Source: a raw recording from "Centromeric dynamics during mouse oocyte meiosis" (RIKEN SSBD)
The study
A collection of confocal time-lapses of mouse oocytes in meiosis, on SUMO, PIAS ligases, Sgo2 and PP2A at centromeres, and on centromeric cohesion.

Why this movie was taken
It is one of several recordings of oocytes expressing mEGFP-PIAS1, a SUMO ligase; a companion set uses a dominant-negative form (C350S). Nobody chose this one for what it shows, so it may be uneventful. Left panel: fluorescence, a maximum projection of 10 planes 2.7 µm apart, with mEGFP-PIAS1 green and H2B-mCherry (chromosomes) magenta. Right panel: transmitted light, middle plane only. There are 105 frames about 9.46 min apart, from 0 to 983.4 min; 0.094 µm per pixel, field 30 µm. The stage at the first frame is not recorded, and no treatment is stated. Limits: the projection removes depth; images are smoothed, gamma 0.8, with one fixed contrast per channel, so a weak channel can show mostly background; bleaching is uncorrected. Seven frames are missing and black. Jumps of the whole field are probably the microscope re-centring.
Question the movie was meant to answer (inferred): where is the PIAS1 fusion relative to the chromosomes over time, and how do the chromosomes behave in an oocyte expressing it?

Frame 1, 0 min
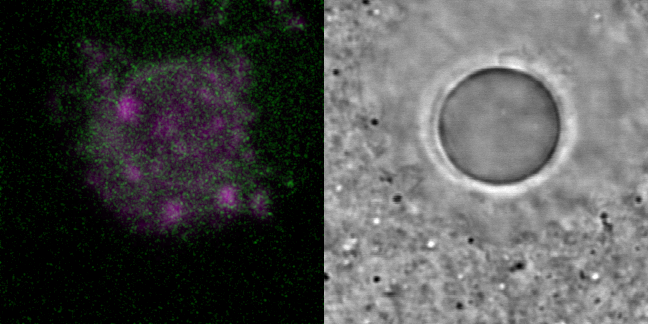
This is a fully intact mouse oocyte nucleus, the germinal vesicle, so the cell is still in prophase I arrest or has not yet visibly left it. Transmitted light shows smooth nucleoplasm against granular cytoplasm, with one compact spherical nucleolus about 11 µm across. In such oocytes, high cAMP keeps CDK1 inactive. When CDK1 switches on, the nucleolus and envelope disassemble, bivalents condense, a spindle forms, and homologues separate as the first polar body is extruded. Cohesin protected by Sgo2–PP2A holds sister centromeres together until meiosis II.

PIAS1 is a SUMO E3 ligase, which helps attach SUMO to substrates, including chromatin proteins. The recording asks where its mEGFP fusion sits and how chromosomes behave in a cell expressing it.

The chromatin is uncondensed: H2B-mCherry is a haze with a few brighter foci, some beside the nucleolus, probably chromocentres of clustered pericentromeric heterochromatin. It forms no complete bright ring around the nucleolus, so the configuration may be non-surrounded or intermediate, though the projection and weak signal leave this open. mEGFP-PIAS1 is dim but clearly nuclear: it rises and falls with H2B-mCherry, is strongest where chromatin surrounds the nucleolus, drops to less than half in chromatin-poor nucleoplasm, and is nearly absent from cytoplasm. The fusion therefore seems to be mostly chromatin-associated already, with no separate centromeric foci resolved. If it is made from injected mRNA, it may still be accumulating.

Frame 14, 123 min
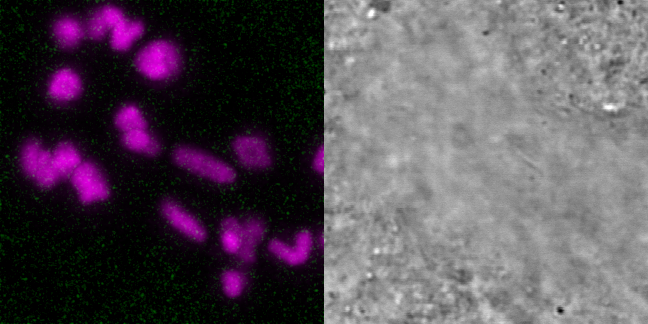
The oocyte has left prophase I arrest, broken down its germinal vesicle and entered prometaphase I. The nucleus kept its outline until 47 min, but by then the nucleolus had lost contrast and chromatin was drawing into threads. By 57 min the nucleolus had gone and the chromatin was a tangle of looping threads, an abrupt switch that fits CDK1 activation driving condensin loading and lamina and nucleolar disassembly. By 85 min the threads had shortened into thick rods, and compaction concentrates H2B-mCherry, which explains much of its brightening.

From 95 min the clumped bivalents spread apart, and they now lie separately in an elongated, granule-poor zone, some beyond the field. Growing microtubules and motors probably push them outward as the spindle assembles, though it is unlabelled. Two rods lie roughly along the zone's long axis, which could be early tension or simply orientation.

The chromatin-associated mEGFP-PIAS1 had fallen by about a third at 47 min and was lost by 57 min, so most of it left the chromatin as the envelope opened, probably diluting into a far larger volume of cytoplasm, though degradation is possible. The condensed bivalents, now much brighter in H2B-mCherry, carry almost none, so bleed-through between the channels is small. No centromeric signal is detectable.

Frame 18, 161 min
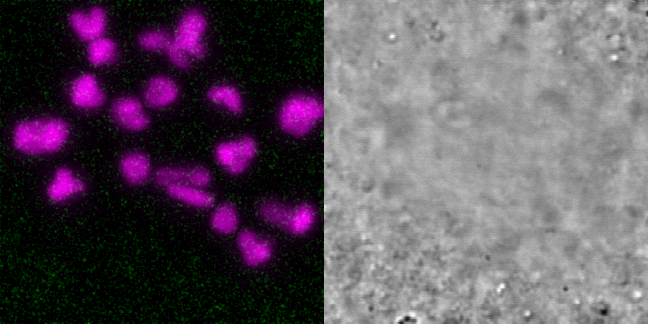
The oocyte is still in prometaphase I, and its bivalents are being rearranged without yet forming a metaphase plate. About 100 min after nuclear breakdown, many shift by a few micrometres between frames, probably as motors and unstable, mostly lateral kinetochore–microtubule contacts move them. In mouse oocytes, stable end-on attachment and biorientation generally take several hours.

Two touching bodies near the middle moved apart by 142 min. They were most likely neighbouring bivalents, since homologues should not separate until anaphase I. Meanwhile the two long rods converged to lie side by side and turned together. They remain stretched while most other bivalents look compact or V-shaped, which fits shared microtubule bundles or tension but proves neither.

The granule-poor zone now looks broader and less elongated, perhaps from spindle growth or rotation, though re-centring or a changed focal plane could also contribute. mEGFP-PIAS1 is slowly rising in the cytoplasm, probably by new synthesis. Averaged over all chromosomes it slightly exceeds the surrounding spindle region from 142 min, but no individual bivalent or centromere stands out.

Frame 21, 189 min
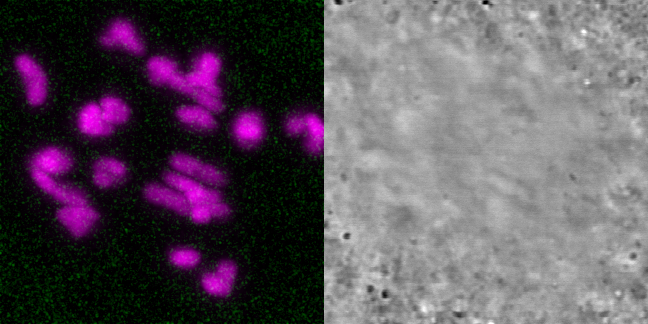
The oocyte is still in prometaphase I, but more bivalents are now stretched along a shared direction, which suggests that the spindle is beginning to impose one axis on them. By 180 min an extended bivalent lies between compact ones at one side, and another rod has appeared near the central pair. By 189 min several rods lie nearly parallel in a central cluster. Fine streaks in transmitted light run roughly the same way and may be microtubule bundles or the chromosomes themselves. Opposing pulls on homologous kinetochores would stretch bivalents like this while cohesin holds the homologues together, although rotation into the viewing plane could also reveal rods.

Alignment is incomplete: no plate has formed, one rod near the edge points differently, and two bivalents about 5 µm apart came together between 180 and 189 min. The side-by-side pair did not persist as a distinct unit, so stable bundling of those two is less likely. mEGFP-PIAS1 resolves no centromeres; only the average over all chromosomes is slightly above the surrounding spindle region.

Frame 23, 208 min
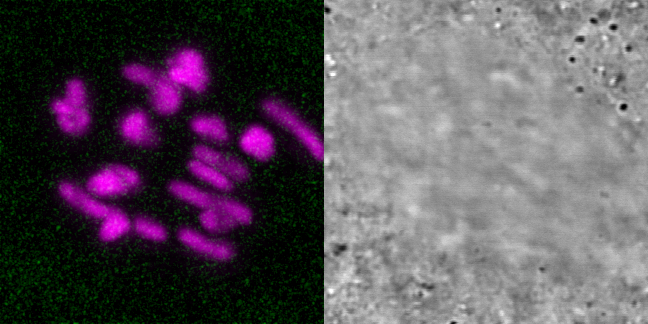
The spindle's influence now seems to reach bivalents at the edges of the group as well as its centre, although the oocyte is still in prometaphase I. Between 189 and 199 min, a V-shaped bivalent at one margin straightened into a rod, and a lobed body at another became a long rod, at least 7 µm and running out of view. By 208 min both lie nearly parallel to the central rods, as does one on the opposite side. Such shared alignment across separate bivalents fits opposing pulls along a bipolar spindle better than chance rotation, but attachments are not visible.

The group has also drawn in, from roughly 26 to 20 µm across the field's height, perhaps as congression begins. Compact bivalents still shuffle: a touching pair parted by 199 min, and one then apparently joined an outer neighbour, so these contacts are transient. No plate has formed. mEGFP-PIAS1 marks no individual centromere, but its average over chromosomes remains slightly above the surrounding spindle region.

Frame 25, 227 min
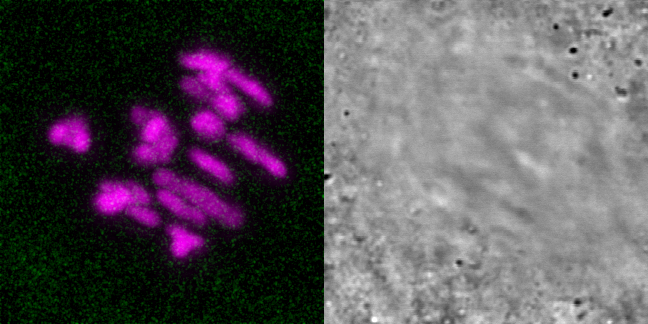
Congression now looks under way: a bipolar spindle is probably drawing stretched bivalents toward its equator, although the oocyte remains in prometaphase I. By 217 min the long rod that ran out of view had moved several micrometres inward and was wholly visible, about 8 µm long. By 227 min most rods share one orientation and sit side by side in a loose band roughly perpendicular to it, the arrangement expected of an early plate. Streaks in transmitted light run parallel to the rods, as spindle fibres would, though chromosomes may contribute.

The process is uneven. Several compact bivalents form clumps at the band's edge, and one lies about 10 µm from its centre along the presumed spindle axis, probably nearer a pole and not yet bioriented. A long rod at that same margin is no longer distinct; it may have turned or merged in projection with a neighbouring cluster.

mEGFP-PIAS1 still shows no convincing centromeric enrichment, but the speckle over chromosomes is not all noise: on average they are about 1.5 times as bright as the surrounding spindle region.

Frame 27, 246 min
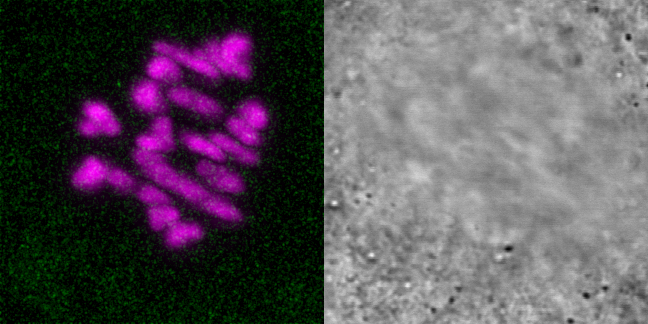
The oocyte is still in prometaphase I. More bivalents now span the presumed equator as stretched rods, but congression is not one-way. Rods sharing one direction are stacked side by side across the middle of the group, as expected if a bipolar spindle is pulling their homologous kinetochores apart while cohesin holds them together. The outlying compact bivalent has drawn roughly 1–2 µm nearer the group, while another compact body has shifted away along the same presumed axis, now trailing a thinner neighbour.

The crowded cluster at one end of the band has opened into separate rods and compact bodies, and a new compact clump lies on the opposite flank. Compact bivalents thus sit on both sides of the rods. They are probably still losing and remaking attachments, although bivalents seen end-on would also look compact. The longest rod, about 11 µm, is probably two overlapping bivalents.

mEGFP-PIAS1 shows no centromeric enrichment; its faint excess over chromosomes persists only as an average.

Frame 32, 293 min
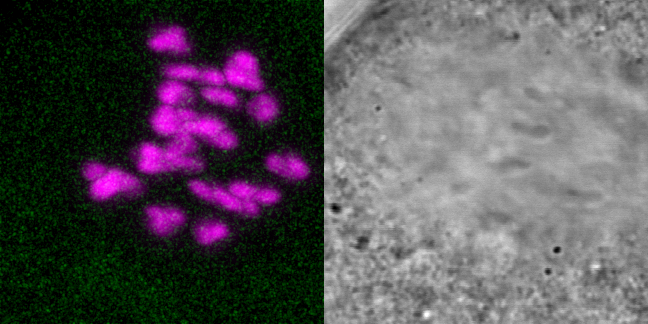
The oocyte remains in prometaphase I. About four hours after nuclear breakdown it keeps stretched bivalents on a shared axis, but it has not drawn the whole set into a plate. One outlying compact bivalent moved inward by 255 min and probably merged with the central cluster by 265 min. Meanwhile, another left the band on the opposite flank by 255 min and stayed out, and one near the first flank remains outlying. Such exchange probably reflects attachments still being lost and remade. The apparent 11 µm rod broke into separate bodies, supporting overlap.

From 265 min a gap divides the bivalents into two groups along the band; its orientation makes homologue separation unlikely. The rods and the fibre-like streaks have turned slightly together, consistent with spindle rotation. By 293 min the cell edge has come into view, but the chromosomes also shift in the field, so re-centring contributes and migration toward the cortex is unproven.

mEGFP-PIAS1 still resolves no centromeres, although chromosomes are on average about 1.5 times as bright as the spindle region around them.

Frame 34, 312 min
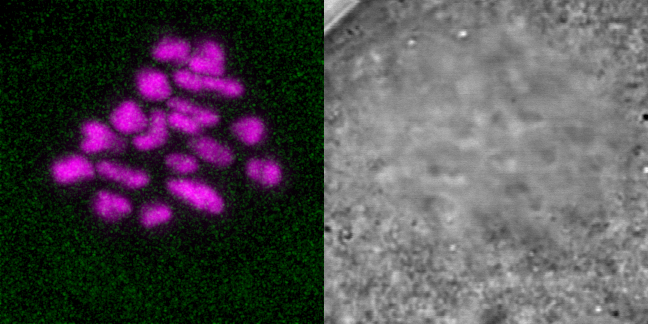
The oocyte is still in prometaphase I, and its spindle has probably turned while the bivalents redistributed along and around it. Bivalents at opposite margins moved in a consistent rotational sense, by up to about 5 µm at one end of the band, and the rods tilted slightly the same way. The cell edge moved much less, so re-centring alone cannot explain this, although tilting in depth could contribute.

The crowded central cluster has opened into about 17 distinguishable bodies, close to the 20 bivalents expected in mouse, with some overlap likely. The gap along the band has filled, so that split was transient and not homologue separation. Rods occupy the middle, while compact bivalents line one flank and two sit apart on the other. Some rods are probably under bipolar tension, whereas the flanking bivalents may still lack stable biorientation or be seen end-on.

No tight plate has formed. mEGFP-PIAS1 shows no centromeric enrichment, only a faint chromosome-wide excess that emerges on averaging.

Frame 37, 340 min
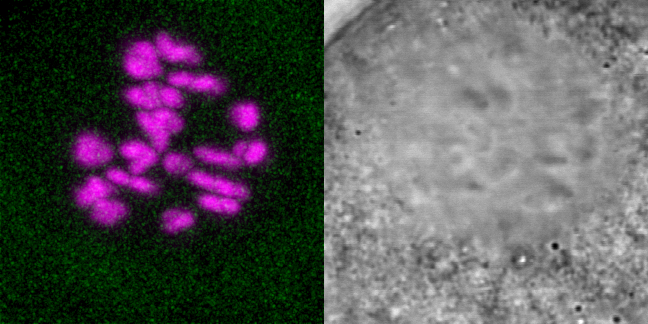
The oocyte is still in prometaphase I nearly five hours after nuclear breakdown, and its bivalents are becoming more clearly stretched without gathering at one equator. On the side facing the two outlying compact bivalents, a single thick rod has given way to two slender, parallel rods, probably because overlapping bivalents separated. A neighbouring bivalent has also narrowed and now lies almost parallel to them. This is what opposing pulls on cohesin-linked homologues would produce.

Elsewhere, two compact bivalents had moved inward by 321 min. By 340 min the bivalents had regrouped into a stacked column and a looser lower group, with compact bodies still on both flanks. The cell edge barely moved, so re-centring cannot explain this; attachments are probably still being remade.

Short dark bars in transmitted light now coincide with several H2B-mCherry rods, so some streaks I read as possible spindle fibres were probably chromosomes. mEGFP-PIAS1 resolves no centromeres, but it continues to be slightly concentrated over chromosomes on average.

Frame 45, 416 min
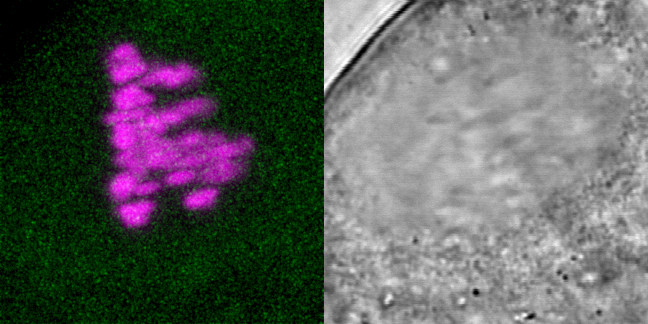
The oocyte is drawing its bivalents together again while still in meiosis I. Up to 378 min they spread into a loose ring around a chromosome-poor centre, with compact ones along both flanks. By 388–407 min they had drawn closer, and rods stacked tightly at one side; their spread along the rod axis fell from about 18 µm at 340 min to 14 µm. At 416 min compact bodies line up in a row across the axis, while fainter, blurred rods lie side by side and reach about 10 µm from it. The rods run back into the row with no gap dividing two sets, so this is probably not anaphase but strongly stretched bivalents whose homologues cohesin still holds, with overlap or motion during the stack blurring some.

The rods have turned by about 25° since 340 min, so the spindle has probably rotated. The nearest chromosomes now lie roughly 4–5 µm from the cell edge, down from about 8 at 340 min, with most of that change by 350 min. This supports spindle migration toward the cortex, though focus may contribute.

mEGFP-PIAS1 is mainly a rising cytoplasmic haze, but chromosomes stand about 1.4 times above the surrounding spindle region, without resolved centromeres.

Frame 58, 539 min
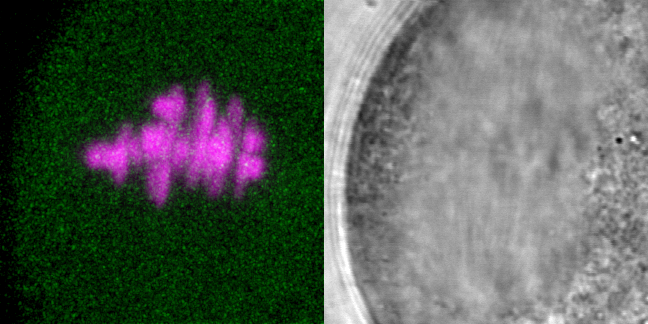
The bivalents have now gathered into a rough metaphase I plate, about eight hours after nuclear breakdown. Homologues have not separated, because no two sets have appeared.

Congression was uneven. The bivalents loosened into about 15 bodies with compact ones on both flanks by 473 min, then drew together by 520 min. At 530 min one compact bivalent stood clear of the plate by a gap, probably after losing an attachment, and by 539 min it touched the plate's flank again. Their spread along the rod axis is now about 10–12 µm. Many lie side by side as slender rods, probably bioriented with cohesin resisting the pull, though a few trail toward the cortex.

Rods and fine parallel streaks together turned roughly 60°, mostly between 426 and 463 min, with rocking and a further turn after 520 min. The streaks extend beyond the chromosomes, so these are probably spindle fibres. The cell edge shifted in the same sense, so whole-oocyte rotation may contribute. The spindle axis now lies nearly parallel to the nearby cortex.

mEGFP-PIAS1 is now visibly enriched along whole bivalents, about 1.6 times the surrounding spindle region, over a rising cytoplasmic haze. This suggests binding along the chromosomes rather than at centromeres alone; no centromeric foci are resolved.

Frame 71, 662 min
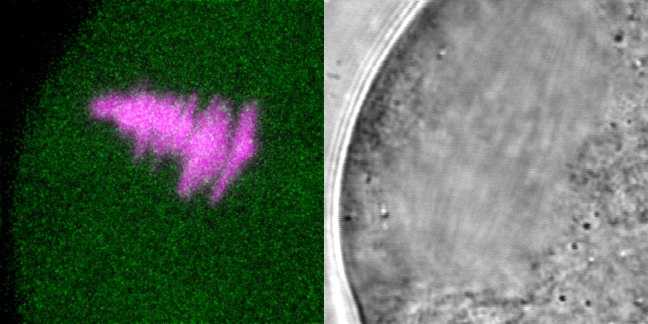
The oocyte is still holding its homologues together about ten hours after nuclear breakdown, and its bivalents are packing into a denser plate after a setback. The plate I described at 539 min was not yet stable: by 577 min the set had loosened to about 14 µm along the spindle axis, with two compact bivalents clear of one flank. By 615 min both had rejoined the group, probably through renewed biorientation, though overlap in projection could help hide them.

By 662 min the cortex-facing half has tightened into a band about 4–5 µm deep, while bivalents on the inner side remain stretched rods roughly 8–9 µm long. Homologues there are probably under strong opposing pulls that cohesin still resists; no two separating sets are visible. The rods rock back and forth by tens of degrees, so the spindle probably swivels while staying roughly parallel to the cortex.

mEGFP-PIAS1 is now plainly enriched on the chromosomes, about 1.7 times the surrounding spindle region, and it outlines the plate and its rods. The enrichment grows while H2B-mCherry changes little, so it is not bleed-through. It covers the bivalents broadly, without distinct centromeric patches.

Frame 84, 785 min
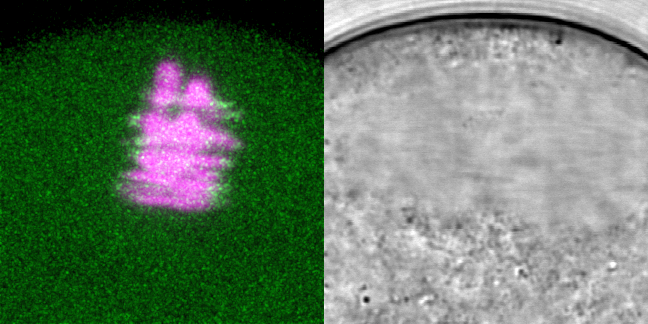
MEGFP-PIAS1 is now concentrated at the pole-facing ends of bivalents as well as along them, its first convincing tip enrichment here. Hints appear along one flank at 709–747 min, and by 756–785 min patches cap rods on both flanks, some beyond the bright H2B-mCherry, so they are not simply bleed-through. The chromosome-wide signal has risen too, to nearly twice the surrounding spindle region. Mouse chromosomes are telocentric, so these tips probably mark centromeres or stretched pericentromeric chromatin; without a kinetochore marker the two cannot be separated. Rising fusion levels, stage-dependent recruitment or better-oriented tips could explain the late appearance, and local SUMO transfer is not shown.

The oocyte remains in metaphase I. After loosening at 719 min, compact bivalents on one flank were drawn in, and rods stacked across a straighter plate, although two compact bodies remain at its cortex-facing end. No separated sets are visible about 12 hours after nuclear breakdown. Two other oocytes expressing this fusion separated their homologues within about 8–9 hours, so anaphase is late here and the fusion alone does not always prevent it. Cortex and rods turned together by about 65–70°, fastest between 738 and 756 min, probably by whole-oocyte rolling, leaving the spindle axis parallel to the cortex.

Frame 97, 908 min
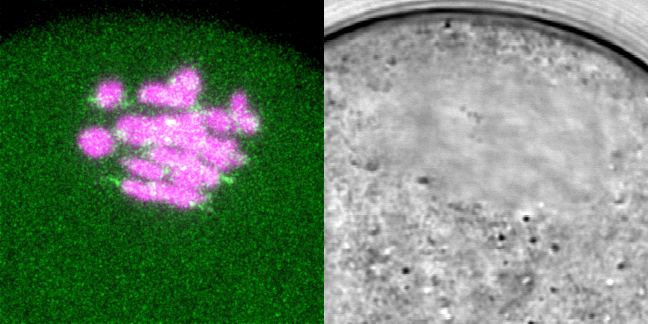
The oocyte is losing its metaphase I plate again, and the pull on its bivalents has probably weakened. At 804–823 min slender rods still span the plate, and mEGFP-PIAS1 patches reach up to about 2 µm beyond the bright H2B-mCherry, as strongly stretched pericentromeric chromatin would. From about 842 min compact bivalents emerge on one flank and gaps open. By 908 min the set has spread from about 11 to 17 µm along the spindle axis, with compact bodies on both flanks and shorter, thicker rods. Over the same period the granule-poor zone shrinks: it filled the width of the field at 813 min, and its visible area has fallen by about a quarter. This suggests that the spindle itself is shortening, although a changed focal plane could contribute.

Weaker or shorter-reaching spindle forces, with attachments lost or remade, could explain the disorder. It is not ordinary anaphase, because rods remain central and no two sets form. One flanking body has PIAS1 patches on opposite sides, as an intact bivalent would, but the other shows none clearly, so premature homologue separation cannot be excluded.

PIAS1 persists both along the bivalents and at rod tips through this disorder, supporting a chromosome-bound pool that is denser near centromeres.

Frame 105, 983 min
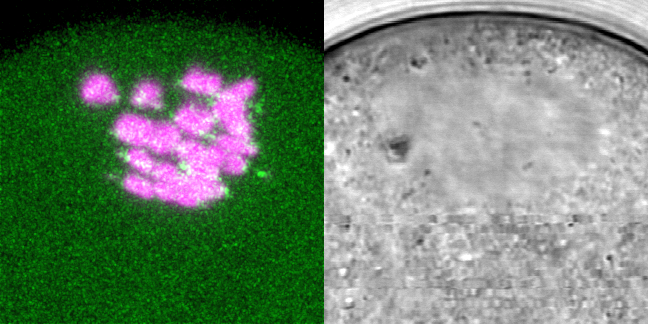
The oocyte ends the recording still in meiosis I, about 15.5 hours after nuclear breakdown, without rebuilding its plate or showing two separating chromosome sets. Its granule-poor spindle zone keeps contracting, to roughly 22 by 14 µm with both ends in view, so the spindle has probably shortened and lost much of its reach, unless it has also tilted or left focus. The inner bivalents keep their shared axis as side-by-side rods. In the cortex-facing half, rods give way to rounder, differently angled bodies, and gaps open from 946 min, so stable biorientation is probably failing unevenly.

The larger flanking body swings toward the cortex beside the smaller one, but neither rejoins the plate. The smaller one touches a neighbour at 946–955 min and is free again by 974 min, so that contact was transient.

mEGFP-PIAS1 still covers the bivalents at nearly twice the level around them and marks rod tips, and by 974–983 min one patch sits over 1 µm beyond the H2B-mCherry, perhaps on stretched pericentromeric chromatin or in a detached aggregate. Patches within the group may be centromeres of shorter or turned bivalents.

Persistent checkpoint signalling from faulty attachments could block anaphase, but PIAS1 overexpression, phototoxicity or culture stress cannot be separated here.

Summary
The oocyte leaves prophase I arrest and builds a metaphase I plate, but never divides. The nucleolus fades at 47 min and the germinal vesicle breaks down by 57 min, probably as CDK1 activates. Chromatin condenses into bivalents, which are thick rods by 85 min and spread apart from 95 min. A spindle, unlabelled but implied by fibre-like streaks at 539 min, should pull homologous kinetochores toward opposite poles while cohesin on the chromosome arms resists. Many bivalents accordingly stretch along a shared axis by 208–227 min, while compact ones keep leaving and rejoining the group, probably as faulty attachments are remade.

The chromosomes approach the cortex by about 350–416 min, gather into a rough plate by 539 min, loosen by 577 min and tighten by 662 min. After loosening again at 719 min they form the straightest plate by 766–785 min, which disperses from about 842 min. The granule-poor spindle zone then shrinks from beyond the 30 µm field at 813 min to about 22 by 14 µm at 983 min. At the end, about 15.5 hours after breakdown, no two separated sets or polar body are visible.

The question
The movie answers this in large part. At 0–38 min PIAS1 is nuclear and follows chromatin, and it is lost from chromatin by 57 min. As the cytoplasmic signal rises, PIAS1 returns along whole chromosomes: detectable only as an average from 142 min, visible by about 501–539 min, plain at 662 min and nearly twice the surrounding level by 785 min. Patches at pole-facing bivalent tips are added at 756–785 min and persist to 983 min. These fit centromeres or pericentromeric chromatin, but no kinetochore marker confirms this.

Chromosome behaviour is clearer: condensation, slow and unstable congression, and no anaphase (57, 208, 539, 785, 908 and 983 min). Of three other oocytes expressing the fusion, two separated homologues about 8–9 hours after breakdown and one did not divide, and both C350S oocytes examined divided. Failure is therefore not an inevitable result of the fusion; whether PIAS1 makes it more likely needs larger numbers and uninjected controls.

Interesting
1. The plate repeatedly forms and loosens (539–577, 662–719, 785–908 min), and the last loosening accompanies a shrinking spindle zone. The other undivided oocyte also loses its plate, with rounder bivalents and a smaller, rounder zone late on. Prolonged arrest may let the spindle collapse, or a weak spindle may cause the instability. In mouse oocytes with too little KIF11, incompletely elongated spindles fail to stretch bivalents at the outer equator (PMC12457643). Tubulin imaging with kinetochore and Mad2 markers, cold-stable microtubule assays and brief Mps1 inhibition would separate these.

2. PIAS1 coats whole chromosomes hours before tip patches appear. In the two C350S oocytes the same measurement finds no chromosomal enrichment, and before breakdown that fusion fills the nucleoplasm instead of following chromatin. Chromosome binding may thus depend on ligase activity or on SUMO conjugates it makes, though expression level and display scaling differ. I am confident of the timing and of the contrast between these recordings, but not of the mechanism. Dose series, endogenous PIAS1 staining, and CENP and SUMO markers would test this.

3. The presumed spindle reaches the cortex with its axis roughly parallel to it from 539 to at least 785 min. This alone probably does not explain the failure: one sister oocyte had a similarly parallel axis shortly before its homologues separated. Depth is lost in projection, so three-dimensional tubulin and actin imaging would be needed to judge orientation.

